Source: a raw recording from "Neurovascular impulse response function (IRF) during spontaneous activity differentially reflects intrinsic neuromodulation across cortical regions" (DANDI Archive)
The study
The authors use widefield imaging of dorsal cortex in awake, head-fixed mice to ask how spontaneous neuronal activity, neuromodulator release and haemoglobin changes relate, while pupil, whisking and body movement track arousal.

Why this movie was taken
It is one of many resting-state recordings, not chosen for what it shows, and may be uneventful. Female Thy1-jRGECO1a mouse with EEG electrodes, windows over both hemispheres, anterior up; no stimulus. Left: population neuronal calcium (jRGECO1a, -7.0 to +9.1% dF/F). Middle: norepinephrine (GRAB-NE, -5.6 to +5.6% dF/F). Right: total haemoglobin, i.e. blood volume (-2.0 to +2.0 uM). Brighter is above and darker below each pixel's clip median, so constant levels are invisible. 181 frames cover 54 s (0.3 s each), excerpted from a longer 10 Hz recording; every second norepinephrine and haemoglobin frame is interpolated. Fluorescence was corrected for haemoglobin absorption, but vessel artefacts can remain; motion and bleaching were not corrected for this movie. Single cells are not resolved; scale not recorded. Pupil (recording median 34% of eye diameter) was 38-42% until 10 s, peaked at 53% at 14-16 s and was 28-30% from 40 s; body movement was greatest at 10-14 s.

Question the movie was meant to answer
How do calcium, norepinephrine and blood volume vary over space and time, with each other and with arousal, during rest?

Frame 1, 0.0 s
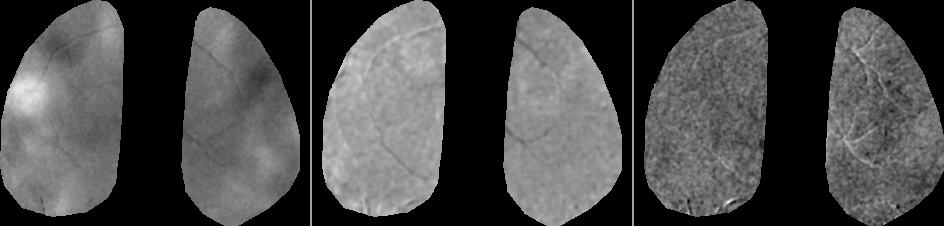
Three coupled systems share this awake mouse's dorsal cortex. Thy1-driven jRGECO1a reports pooled calcium, mostly from excitatory pyramidal neurons and their processes. GRAB-NE reports extracellular norepinephrine, which locus coeruleus axons release widely across cortex, typically as arousal rises. Total haemoglobin follows blood volume: in other work, local activity dilates arterioles within a second or two, while norepinephrine often constricts vessels, although locus coeruleus activation can also raise flow (PMC12516802), so blood volume need not simply copy calcium. The recording asks how the three covary when nothing is imposed on the animal.

At this moment the mouse is moderately aroused, its pupil somewhat above the recording median and the larger dilation still to come. Neurons are active locally: a compact population in left lateral cortex, probably somatosensory, is well above its median, while cortex just anterior to it is below. The right hemisphere has a similar low patch but no equally strong focus, so the activity is not fully mirrored. The norepinephrine signal is slightly raised across both hemispheres, by about 1.4% on the left and 0.7% on the right, without a focus; the thin lines there follow vessels and are probably residual absorption or motion. Blood volume is raised along branching surface vessels, mainly on the right, whereas the tissue between them is below median. The active left focus has no matching blood-volume rise yet.

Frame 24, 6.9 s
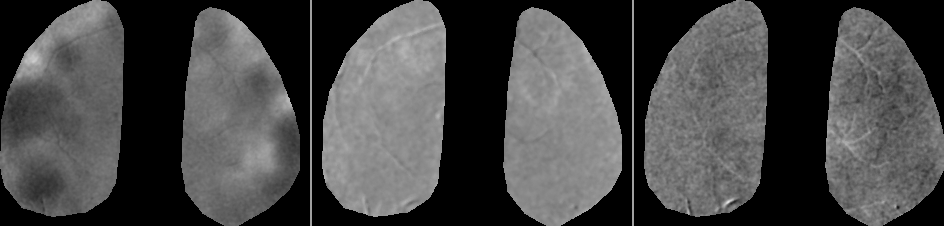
Cortical neurons are passing activity among regional populations in brief bursts, while the norepinephrine supply stays fairly steady. The left lateral population quietens within about a second; right lateral cortex becomes active at 0.9 to 1.2 s, and at 1.5 s lateral cortex fires on both sides together. The left fires again at 2.1 s and most strongly at 3.6 s. By 4.5 s that burst has gone and medial cortex is raised in both hemispheres, a near-mirrored pattern that suggests shared callosal or thalamic drive. Now left lateral and posterior populations, and part of right lateral cortex, are below median, probably because synchronous input has lapsed or inhibition has increased.

GRAB-NE shows no sustained cortex-wide change, only a short rise of about 1.5% near 6.6 s, which fits the fairly steady pupil and argues against norepinephrine surges timing these bursts. Right lateral tissue holds about 0.4 uM more blood than the rest of its hemisphere at 2.4 s, and right medial tissue does so at 5.4 s, each about a second after its neurons fired; small local arteriolar dilations fit. The left burst is followed by little. Vessel contrast sharpens and fades within about a second, so the vascular rise I noted earlier may partly be motion or pulsation.

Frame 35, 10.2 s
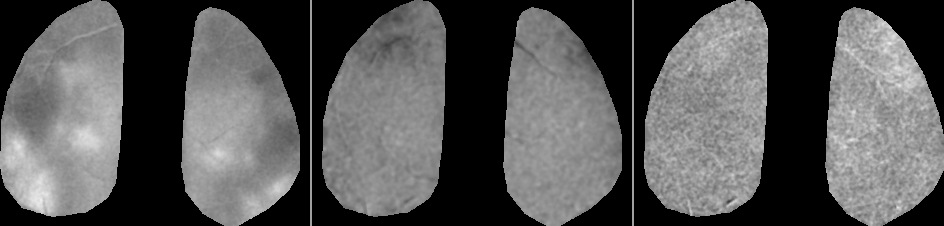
Cortical neurons switch from brief local bursts to a broader active state that spans both hemispheres, just as the period of greatest body movement begins. At 8.4 s a left lateral population and the right lateral edge fire while medial and posterior cortex is low. By 9.0 s the left activity has split into a posterolateral focus and a compact anterior one, and by 9.6 s posterior and medial populations are raised on both sides and lateral cortex is below median. This pattern lasts to 10.2 s. The shift could be a travelling wave or regions recruited in turn. Its bilateral form probably reflects movement-related and arousal input, though cause and order are unproven.

Norepinephrine has not surged. Anterior GRAB-NE signal falls while anterior blood volume rises, mainly on the right; because haemoglobin absorbs light, under-correction or motion could produce this opposition. The blood-volume rise is not centred on the active posterior cortex, so it is not clearly a response to that activity.

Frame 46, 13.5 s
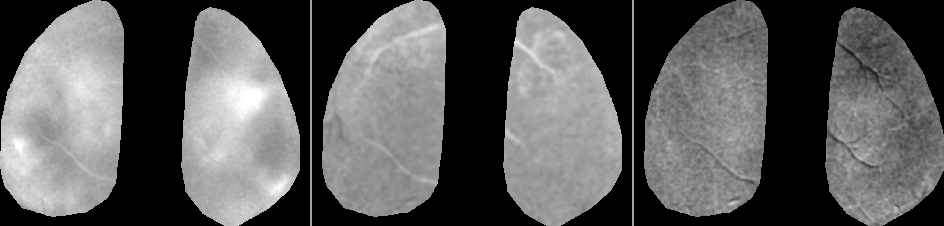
The moving mouse's cortex stays broadly active while its active populations are reshuffled, and norepinephrine starts to rise. From 11.1 s mean calcium stays about 5% above median on the left and 3 to 4% on the right, except for a left lateral patch that is less raised; such a lasting, hemisphere-wide rise differs from the earlier sub-second bursts. A left anterior focus is strong at 12.9 s; by 13.5 s the strongest activity is on the right, in central-to-anterior and posterolateral populations. Movement, whisker feedback and arousal inputs probably recruit these regions unevenly, although none can be separated here.

GRAB-NE climbs across both hemispheres to about 2% at 12.0 s, dips at 12.6 s and recovers by 13.5 s, just before the pupil peak. Locus coeruleus release would fit that spread, but the signal is not yet a clean surge. Blood volume falls, most clearly in right anterior cortex, yet medial cortex on both sides, where calcium is strongly raised, keeps about 0.3 to 0.4 uM more than the rest of its hemisphere. Activity-driven dilation there against a broader constriction is possible, though the drop begins within 0.6 s, and paired light-dark vessel edges show that brain motion contaminates both signals.

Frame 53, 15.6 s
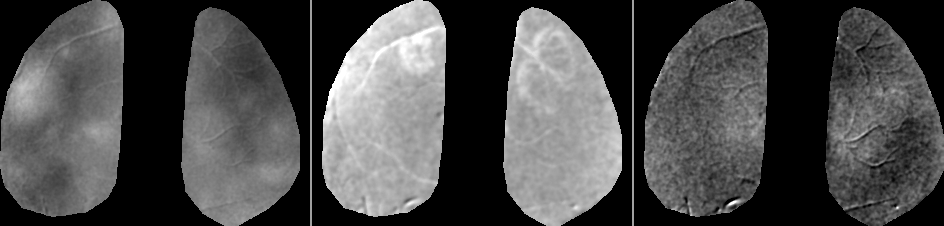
Cortical neurons reach their strongest shared burst so far, then fall quiet as norepinephrine rises at the pupil peak. From the right central focus, activity spreads medially and backward while left medial cortex joins, and by 14.1 s both hemispheres carry a near-mirrored burst that leaves lateral patches low. It collapses by 15.0 s; lateral populations then fire on both sides at 15.3 s, and by 15.6 s just over half of cortex is below median. Lost movement-related drive or recruited inhibition could explain the quiet.

GRAB-NE is raised by 14.4 s, dips at 15.0 s and is broadly bright at 15.6 s, strongest on the left and in paired anterior-medial patches. This supports the locus coeruleus release I suspected, outlasting the calcium burst.

Arterioles probably dilate in central-medial cortex. Blood volume there exceeds the rest of the hemisphere by up to 0.8 uM on the right and 0.6 uM on the left at 15.0 s, about a second after the burst and where it occurred, and a smaller excess remains at 15.6 s. Over the whole hemisphere blood volume falls quickly as GRAB-NE rises; sharp vessel edges and imperfect absorption correction may contribute to that opposition, so constriction by norepinephrine remains unproven.

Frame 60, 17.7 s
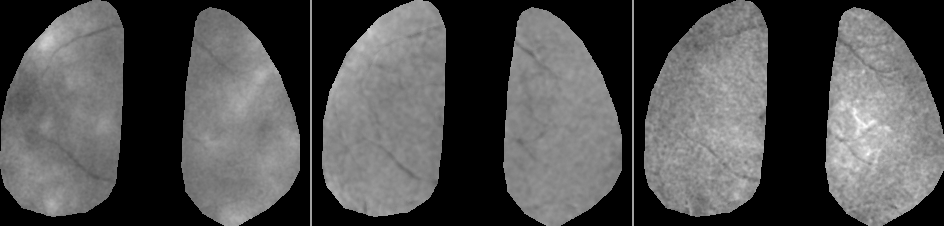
Cortical norepinephrine peaks and falls back while blood returns to the tissue, and arterioles probably dilate in central-medial cortex. Neurons are quiet nearly everywhere: anterior-medial populations fire at 16.2 s, but the cortex then sinks to about 3% below median at 16.5 s, before posterior-medial populations fire on both sides at 16.8 s and fade to weak activity by 17.7 s.

GRAB-NE is highest across both hemispheres at 16.8 s, about 4% above median, just after the pupil peak, while tissue and large vessels have their lowest blood volume. Paired anterior-medial patches brighten most, probably through denser sensor expression or local release. Locus coeruleus release with norepinephrine-driven constriction fits. However, GRAB-NE drops to near median within 0.9 s, probably too fast for clearance and sensor unbinding alone, so the near-mirror relation again suggests imperfect absorption correction.

Blood volume then rises in both hemispheres. By 17.4 to 17.7 s, fine branches on the right brighten while larger neighbouring vessels, perhaps veins, stay dark. Central and medial tissue on the right fills more than its surroundings, about a second after the 16.8 s calcium focus, which fits neurovascular coupling, though rebound from constriction could contribute.

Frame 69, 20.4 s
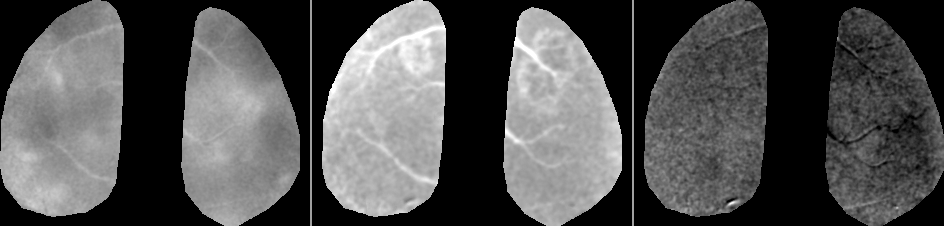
Cortical neurons turn from medial to lateral populations on top of a broad rise, while blood volume and norepinephrine swing in opposite directions. After a mostly quiet moment with a right posterolateral focus at 18.0 s, mean calcium rises on both sides at 18.6 s, medial and central cortex leading, and stays about 2% above median. Activity appears in left posterolateral cortex at 19.2 s, and from 19.8 to 20.1 s strong left anterolateral and right lateral populations fire together. They probably include sensorimotor areas linked across the hemispheres; the burst has gone by 20.4 s.

Central and medial tissue is fullest relative to its surroundings at 18.0 s, on both sides and most on the right, as expected after the 16.8 s firing. The fine branches lose contrast by 18.6 s as motion-like edges appear, but part of the local excess remains to 19.8 s, so local dilation probably outlasts the moving edges. Whole-hemisphere blood volume partly recovers by 19.8 s, then falls on both sides and along right vessels.

GRAB-NE is low at 18.0 s and broadly high at 20.4 s. Renewed release with constriction is possible, but bright vessels and the repeated opposition make an absorption artefact hard to exclude. Paired anterior-medial patches, low then high, may reflect uneven sensor expression or local release.

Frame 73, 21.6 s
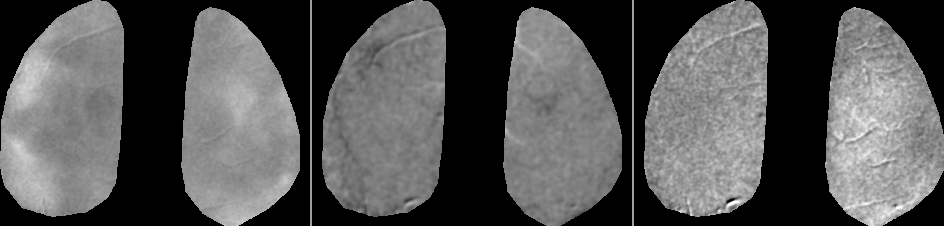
Cortical neurons hand activity outward from medial to lateral populations again, while blood returns to the tissue. A right central-medial population fires strongly at 20.7 s while lateral cortex on both sides is low. By 21.0 s activity has reached left lateral and posterior cortex, and by 21.3 s right lateral cortex too; at 21.6 s the left lateral populations remain active. Repeating the 19.8 s order suggests linked medial and lateral networks, perhaps alternating through inhibition or thalamic input, though a travelling wave is possible.

Blood volume climbs in both hemispheres, most in right central cortex, where tissue begins to recover by 21.0 s while larger vessels stay low. Arteriolar dilation after the central burst fits, but the rise is much broader than that focus.

GRAB-NE falls to about median. Easing norepinephrine constriction could let blood return, but the mirror relation still favours absorption artefact. The anterior-medial patches fade with the whole signal, making separate local release less likely than I suggested.

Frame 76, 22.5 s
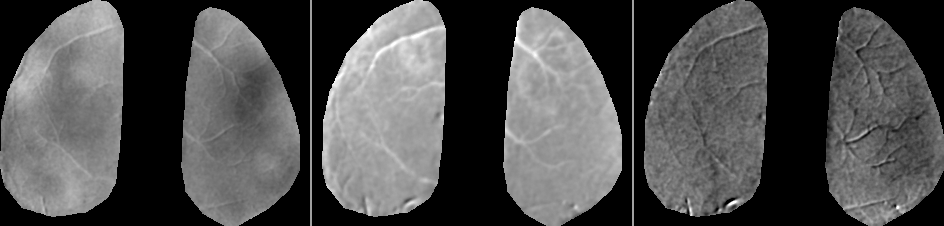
Lateral cortical neurons fire a second burst, this time on both sides, and then fall quiet. As the left lateral activity weakens, a right anterolateral population fires at 21.9 s. By 22.2 s left anterolateral cortex is strongly active together with right lateral cortex further back, while medial cortex stays lower. These may be sensorimotor populations engaged through callosal or shared thalamic input. By 22.5 s only weak left lateral activity remains, and right central-to-lateral cortex is below median, consistent with lost drive or recruited inhibition.

Blood volume falls across both hemispheres as GRAB-NE rises, with bright vessels and no detectable lag. Lateral firing would be expected to dilate arterioles after a delay, so this broad, immediate fall is not a response to it. Norepinephrine constriction cannot be excluded, but repeated reversals within about two seconds look too fast for it. Cardiac pulsation near 10 Hz, undersampled by the camera, could contribute alongside motion and imperfect absorption correction.

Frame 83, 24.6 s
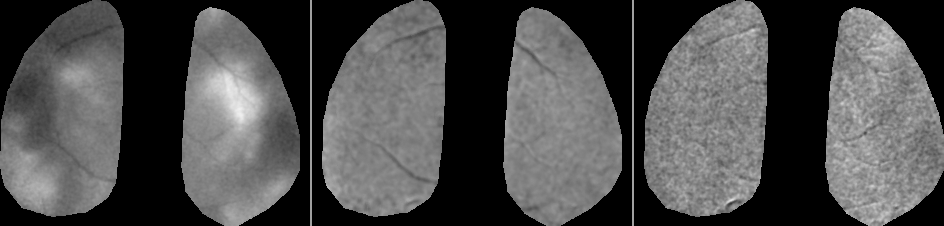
Norepinephrine signalling now looks more like a real transient, while cortical neurons alternate from lateral back to medial populations. GRAB-NE rises across cortex by 22.8 s, most in paired anterior-medial patches, ring-like on the right. These remain bright to 23.4 s and faintly to 24.0 s, after the neighbouring left vessel has dimmed and reversed, then fade by 24.6 s. Their persistence argues against pure vessel artefact. They are the same sites that brightened with the whole cortex at 15.6 to 16.8 s and 20.4 s, and the left patch again changes about one and a half times as much as its hemisphere, so denser sensor expression is likelier than separate local release.

Blood volume is lowest near 22.8 s, stays low through 23.4 s and recovers as GRAB-NE falls. Norepinephrine constriction is somewhat more plausible, although the absence of a clear lag keeps absorption artefact in play.

Lateral populations fire together at 23.4 s; after a mostly quiet 24.0 s, a strong right central-medial burst builds with a smaller left focus. Blood volume rises on the right simultaneously and more broadly, too early to be that burst's dilation.

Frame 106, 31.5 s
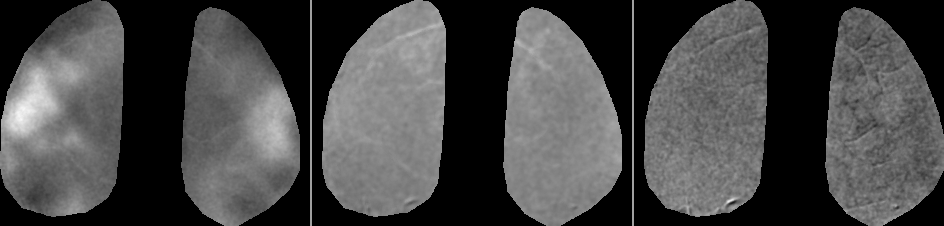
Blood repeatedly fills right central cortex after its neurons fire, which is probably local arteriolar dilation. Central tissue on the right is about 0.3 uM fuller than the rest of the hemisphere at 25.2 s, after the burst seen at 24.6 s. The population there fires again at 27.6 to 28.2 s, joined by left lateral and posterior populations, and its tissue excess grows to about 0.7 uM at 28.8 s, with fine right branches bright and calcium already falling. Many branches lack the paired light-dark edges that marked motion at 25.8 s. A faint central patch outlasts the general fall at 30.0 s, and the branches are dark by 31.5 s. Location, delay and persistence fit neurovascular coupling, though the whole hemisphere also fills, so only the local excess can be credited to it.

GRAB-NE is lowest at 28.8 s, with a darker ring-like right anterior-medial patch, and highest with bright vessels at 30.0 s, when blood volume is low. Norepinephrine-driven constriction could help blood leave, but under-corrected absorption remains possible.

Lateral neurons fire on both sides at 25.8 s and much more strongly at 26.4 s, again along both lateral edges at 29.7 s and at 31.5 s, with the medial-to-central burst between them, repeating the medial-lateral exchange.

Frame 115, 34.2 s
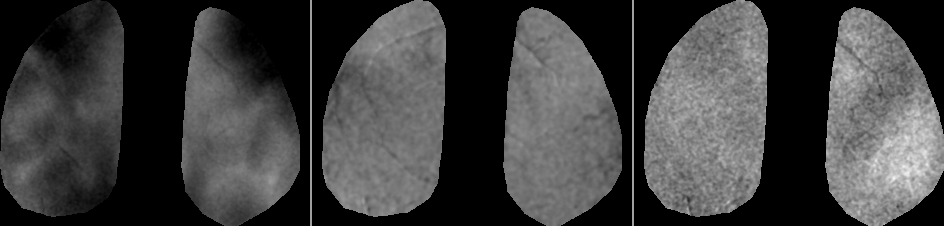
Right posterolateral arterioles probably dilate after repeated neuronal firing, giving evidence for neurovascular coupling that lasts longer than the central filling at 28.8 s. Neurons there fire intensely at 31.8 s while the left is mostly quiet. Lateral populations on both sides fire at 32.4 s, the left activity moves anterolaterally by 33.0 s, and both sides fire again at 33.6 to 33.9 s before weakening by 34.2 s, with anterior cortex lowest.

Blood volume in right posterolateral tissue shows no excess at 31.8 s, exceeds the rest of the hemisphere by 0.3 uM at 32.4 s and 0.5 uM at 33.0 s, and keeps growing to 0.7 uM at 34.2 s after calcium has fallen. The rise is diffuse and lasts nearly two seconds, so motion explains it poorly. GRAB-NE at the site falls only 0.3 to 0.4% below its surroundings, which may be residual absorption by the extra blood. Left lateral tissue gains about 0.35 uM at 32.4 to 33.0 s after its own firing, then loses most of it although the neurons fire again, so the response there is smaller and briefer.

GRAB-NE is raised at 31.8 to 32.4 s, with anterior-medial rings again, then falls to about median or below; easing constriction could help the filling but not explain its location.

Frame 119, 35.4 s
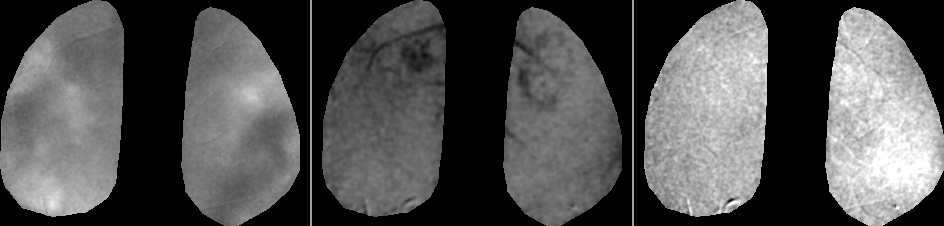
Right posterolateral arterioles probably stay dilated for another second after the local neurons fall quiet. Blood volume there exceeds the rest of the hemisphere by about 0.9 uM at 34.8 s, the most so far, and fine branches stand out from 34.5 to 35.1 s, although calcium is mostly low nearby. GRAB-NE at the same site dips about 0.8% below its surroundings at 34.8 s and then recovers while the local filling persists, so the dip is probably absorption by the added blood and cannot explain the filling. By 35.4 s blood volume has risen across both hemispheres, more broadly than any recent firing.

Norepinephrine falls cortex-wide, with paired anterior-medial patches darkening progressively from 34.5 s even as the adjacent left vessel reverses from bright to dark. Declining release acting on regions of denser sensor expression, or of stronger innervation, would fit. Blood volume is also raised at these patches by 34.8 s, so either local easing of constriction or residual absorption could contribute.

Meanwhile, left anterior-to-central neurons fire strongly at 34.5 s and weaken by 34.8 s as a right central focus appears. Left central-medial neurons fire at 35.1 s, leaving weaker scattered foci.

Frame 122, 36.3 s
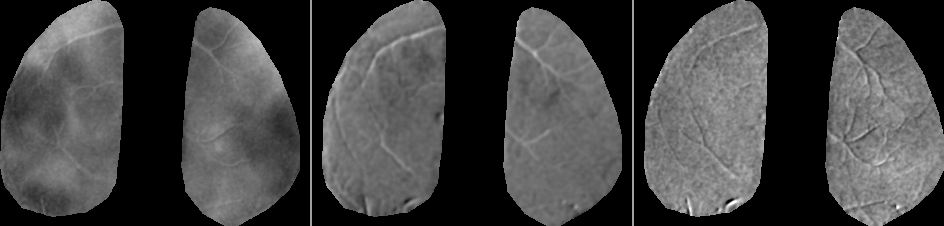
The right posterolateral arterioles probably return gradually toward resting tone now that local neurons have stayed quiet. Their tissue still holds about 0.6 uM more blood than the rest of the hemisphere at 35.4 s and about 0.4 uM at 36.0 s, nearly four seconds after the filling began, and the remaining excess is fading at 36.3 s. A decay over seconds is what loss of activity-driven dilation predicts. The much steeper fall shared by both hemispheres has brought total blood volume back to median, and probably includes the pulsation or motion suspected earlier. Paired light-dark vessel edges now show brain motion, so the broad peak at 35.4 s may have overstated the overall filling.

Norepinephrine recovers toward median by 36.3 s. The anterior-medial patches remain low at 36.0 s although the adjacent vessels have reversed to bright, again favouring regional sensor or release differences over pure vessel artefact. Rising norepinephrine could aid constriction, but absorption error could produce the same opposition.

Meanwhile, right anterolateral neurons fire at 35.7 s and left lateral neurons at 36.0 s; by 36.3 s activity is mainly anterior, and lateral cortex on both sides is low.

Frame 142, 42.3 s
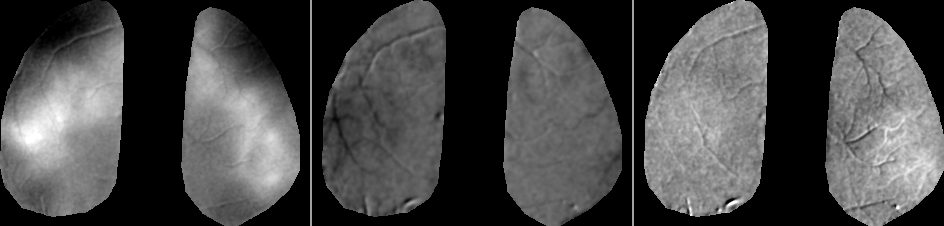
Cortical neurons shift from mirrored anterolateral firing to larger bilateral bursts further back as the pupil settles near its smallest. Anterolateral populations fire at 37.2 s beside low lateral patches; after a weak spell at 38.4 s they fire again as paired foci at 39.3 s, most strongly at 39.6 s, and again at 40.2 to 40.5 s. Left lateral and right posterolateral populations then fire at 41.1 s, and the right posterolateral one more intensely at 41.7 to 42.0 s. At 42.3 s a broad band runs from medial to lateral cortex in both hemispheres, while anterior cortex is deeply low. Larger synchronous events are known from low arousal, so shared thalamic or callosal drive is plausible; the anterior trough may be a silent phase or inhibition.

GRAB-NE swings rather than following pupil size: it is high at 37.2 s, low at 38.4 s with dark anterior-medial patches, slightly above median at 39.6 to 40.2 s, and low again at 42.3 s. Blood volume still moves oppositely, so absorption error remains possible.

Right posterolateral blood volume is level with its hemisphere at 41.4 s and about 0.5 uM above it by 42.0 s. This follows the firing that began there at 41.1 s by roughly a second, so arteriolar dilation is probable.

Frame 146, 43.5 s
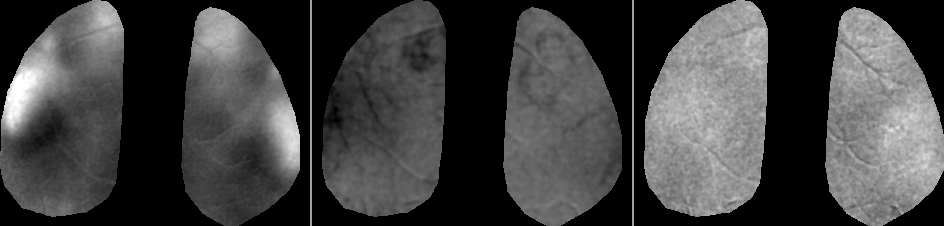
Right posterolateral arterioles probably remain dilated after the firing of 41.1 to 42.3 s, strengthening the coupling suspected there. Fine branches and surrounding tissue are fullest at 42.6 s, about 0.6 uM above the rest of the hemisphere, while larger anterior vessels stay dark. The peak comes 0.6 to 0.9 s after the strongest local firing at 41.7 to 42.0 s, and the tissue still holds about 0.45 uM extra at 43.2 s although calcium there has turned deeply low. The branches fade by 43.5 s, leaving a diffuse rise.

The broad neuronal band collapses by 42.6 s, lasting longest in left lateral cortex. Lateral populations then fire intensely on both sides at 42.9 s, lapse at 43.2 s and fire again at 43.5 s. Cortex that was active at 42.3 s, just medial to or behind them, is now deeply low, consistent with inhibition or a silent phase. This fast, mirrored firing fits low arousal, though sleep is not shown.

GRAB-NE stays low, with left lateral cortex and the left anterior-medial patch darkest. The right posterolateral site lies only 0.3 to 0.4% below the rest of its hemisphere, a small dip that absorption by the extra blood could produce.

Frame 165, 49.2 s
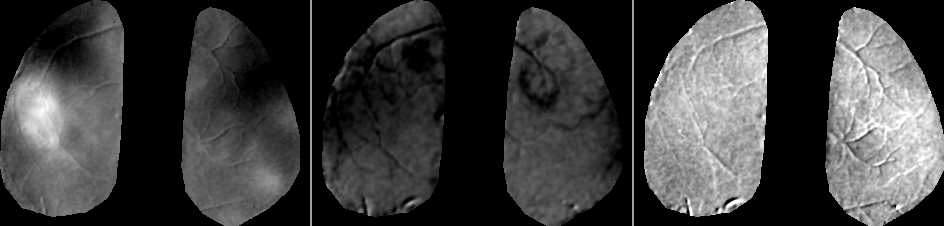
Cortical neurons exchange activity rapidly between anterior and lateral-to-posterior populations on both sides while the pupil stays small. The 43.5 s lateral burst has gone by 44.4 s, but lateral cortex fires again on both sides at 44.7 s with left anterior cortex. Anterior and right anterolateral populations are active at 45.0 to 45.3 s, and nearly the whole cortex is low by 46.5 to 46.8 s. Left lateral and right posterolateral neurons then fire at 47.4 s and again at 48.0 s, more anterior bands at 48.3 s, lateral-to-medial bands at 48.6 s, and left lateral cortex at 49.2 s, with anterior cortex deeply low. Each handover takes one or two frames. Reciprocal inhibition or thalamic drive could produce this exchange.

Blood volume becomes high anteriorly and low posteriorly by 45.3 s and stays so at 46.2 s, after anterior firing fades. Delayed arteriolar dilation fits, though GRAB-NE is lowest anteriorly, so absorption error may contribute there. Right posterolateral tissue regains about 0.5 uM over the hemisphere at 48.6 s, after its 47.4 and 48.0 s firing. By 49.2 s blood volume is high everywhere with bright vessels, too broad for the left focus.

GRAB-NE stays mostly low, falling furthest at 49.2 s. The anterior-medial patches remain dark even when blood volume is only slightly raised at 47.4 s, favouring low norepinephrine acting where sensor or innervation is denser.

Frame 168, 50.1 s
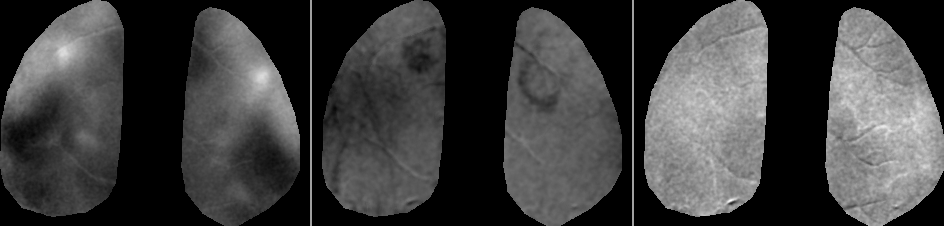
Cortical neurons complete a lateral-to-medial-to-anterolateral handover within 0.9 s, keeping up the quick exchange of the preceding seconds but passing through medial cortex. Left lateral activity shrinks by 49.5 s as right central-medial and posterior neurons fire, with anterior cortex deeply low. By 49.8 s central-medial populations are active on both sides, and the left anterolateral edge has joined. At 50.1 s paired anterolateral foci replace that trough, while left lateral and right posterolateral cortex, both active at 49.2 s, are deeply low. Rebound after a silent phase, paced by shared thalamic or callosal drive, is plausible; a travelling wave is also possible.

GRAB-NE recovers gradually toward median as blood volume falls, so absorption error may contribute. The anterior-medial patches stay dark after the adjacent left vessel has nearly faded, again favouring regional release or sensor differences. Blood volume shows no distinct rise at the earlier left lateral focus, so delayed arteriolar dilation is not evident there.

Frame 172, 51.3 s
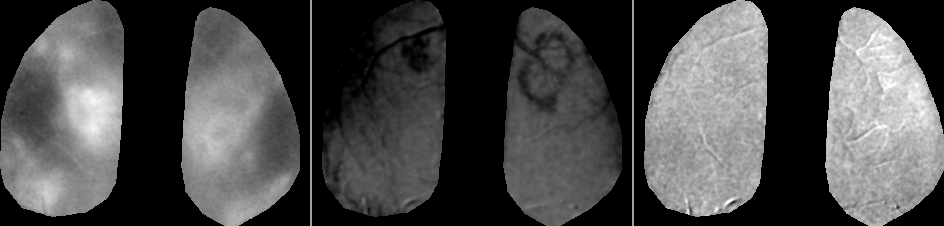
Cortical neurons complete another lateral-to-medial handover, while the norepinephrine signal falls to one of its lowest levels. The paired anterolateral activity spreads back along the lateral edges and peaks on both sides at 50.4 s, strongest on the left, then collapses by 50.7 s. A small left central-medial focus appears at 51.0 s and becomes a large burst by 51.3 s, with weaker right central-medial and posterior activity. Lateral cortex stays low, consistent with a silent phase or inhibition after its burst.

GRAB-NE declines from 50.7 s, deepest in left anterolateral cortex and along dark vessels. Blood volume rises most on the right, so it does not simply mirror that left-sided loss; motion or oxygenation-related absorption could still contribute. The anterior-medial patch and rings darken in place, and the upper right ring, seen in earlier episodes, reappears; fixed sensor-expression differences, perhaps at viral injection sites, are likelier than locally patterned release.

The left lateral burst leaves no distinct blood-volume focus, so arteriolar dilation is not evident there within a second.

